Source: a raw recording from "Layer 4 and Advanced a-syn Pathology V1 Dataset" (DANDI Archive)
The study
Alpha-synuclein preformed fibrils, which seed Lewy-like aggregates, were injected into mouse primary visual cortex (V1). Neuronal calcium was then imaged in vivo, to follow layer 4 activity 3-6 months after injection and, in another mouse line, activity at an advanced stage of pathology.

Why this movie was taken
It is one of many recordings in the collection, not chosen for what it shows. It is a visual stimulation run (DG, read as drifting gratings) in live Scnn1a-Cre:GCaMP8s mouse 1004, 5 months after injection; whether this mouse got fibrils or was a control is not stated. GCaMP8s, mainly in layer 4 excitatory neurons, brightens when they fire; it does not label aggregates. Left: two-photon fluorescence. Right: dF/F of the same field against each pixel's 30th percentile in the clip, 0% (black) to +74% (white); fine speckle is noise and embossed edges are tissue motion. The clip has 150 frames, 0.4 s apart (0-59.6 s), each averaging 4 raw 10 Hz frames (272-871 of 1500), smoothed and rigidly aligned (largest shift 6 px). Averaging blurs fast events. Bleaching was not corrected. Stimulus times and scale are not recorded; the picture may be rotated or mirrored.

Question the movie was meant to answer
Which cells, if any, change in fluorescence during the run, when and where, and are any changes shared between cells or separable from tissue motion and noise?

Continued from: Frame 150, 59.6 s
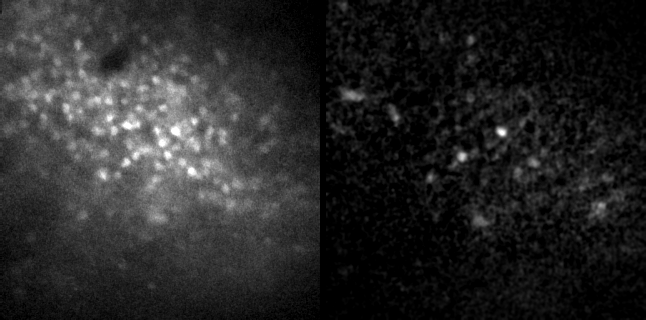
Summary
In mouse V1, layer 4 excitatory neurons combine visual input from the thalamus with local excitation and inhibition. Spiking raises calcium and brightens GCaMP8s. Here, activity was sparse: a few somata at a time brightened for about one to several seconds while most neighbours stayed near baseline. Much of it followed a 4.0 s beat. One mid-band soma fired near 2, 6, 10, 14, 18, 22, 26, 34, 54 and 58 s, and other cells joined it on some cycles, five of them at both 22.0 and 54.0 s. Two touching band neurons burst in overlapping sequence at 19-25 s and again, in reverse order, from 52 s. Strong bursts followed at 33.2 s and 43.6 s.

Between quiet spells (17.2, 42.4 s), the neuropil repeatedly rose and fell within about a second, for example around 12.0, 15.6, 18.8, 40.0 and 56.0 s, probably reflecting shared activity in dendrites and axons. Tissue movement disrupted the signal at 2.4-2.8, 32.8-34.4 and 44.0-45.2 s, and after 34 s the plane did not fully return. Nothing can be assigned to alpha-synuclein.

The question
Largely answered. Single-cell changes are clear: compact somata brighten against quiet or falling surroundings, for example at 10.0, 16.4, 22.4, 33.2 and 58.4-59.6 s. Many are timed: 32 of 188 active spots recur at 4.0 s intervals more closely than chance (about 2 expected), mostly in two groups roughly 1.6 s apart. The same beat appears in grating runs from three other mice and not in a spontaneous run from this mouse. These cells are therefore probably responding to the visual stimulus, although without stimulus times neither the grating nor its onset can be assigned.

Shared change is also probable in the neuropil. Its swings scale with local labelling, leave the soma pattern and contrast intact, and tend to peak near the start of each 4 s cycle. Somata rise too, but by a smaller fraction (about 16% against 24% at 7.6 s), which is why many look dark. The vessel core follows its surroundings, as expected from out-of-focus light. Motion dominates at 2.4, 32.8, 34.4 and 45.2 s. Without treatment identity, nothing can be linked to pathology.

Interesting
1. Cells locked to the same 4.0 s beat fired at different phases and on different cycles. The active population resembled itself at multiples of 4 s, most at 12, 20, 32 and 44 s, as a fixed sequence of several gratings would produce. Confidence is high for the beat, moderate for a visual cause and low for the sequence. Recover stimulus times and average by direction.

2. Broad neuropil swings were proportionally larger than somatic ones. Shared input may reach dendrites and axons while driving few cells to spike, but neuropil light also overlaps the somata. Confidence is moderate that the swings are neural. Subtract local neuropil, and add a calcium-insensitive label to exclude depth or power changes.

3. Two touching neurons burst in overlapping sequence twice, in opposite orders (19-25 s, 52-59 s). A one-way drive from one to the other would not readily reverse, so shared input with different tuning is more likely. Confidence is moderate for separate bursts and low for the mechanism. Map tuning over repeated trials and stimulate one cell while recording the other.

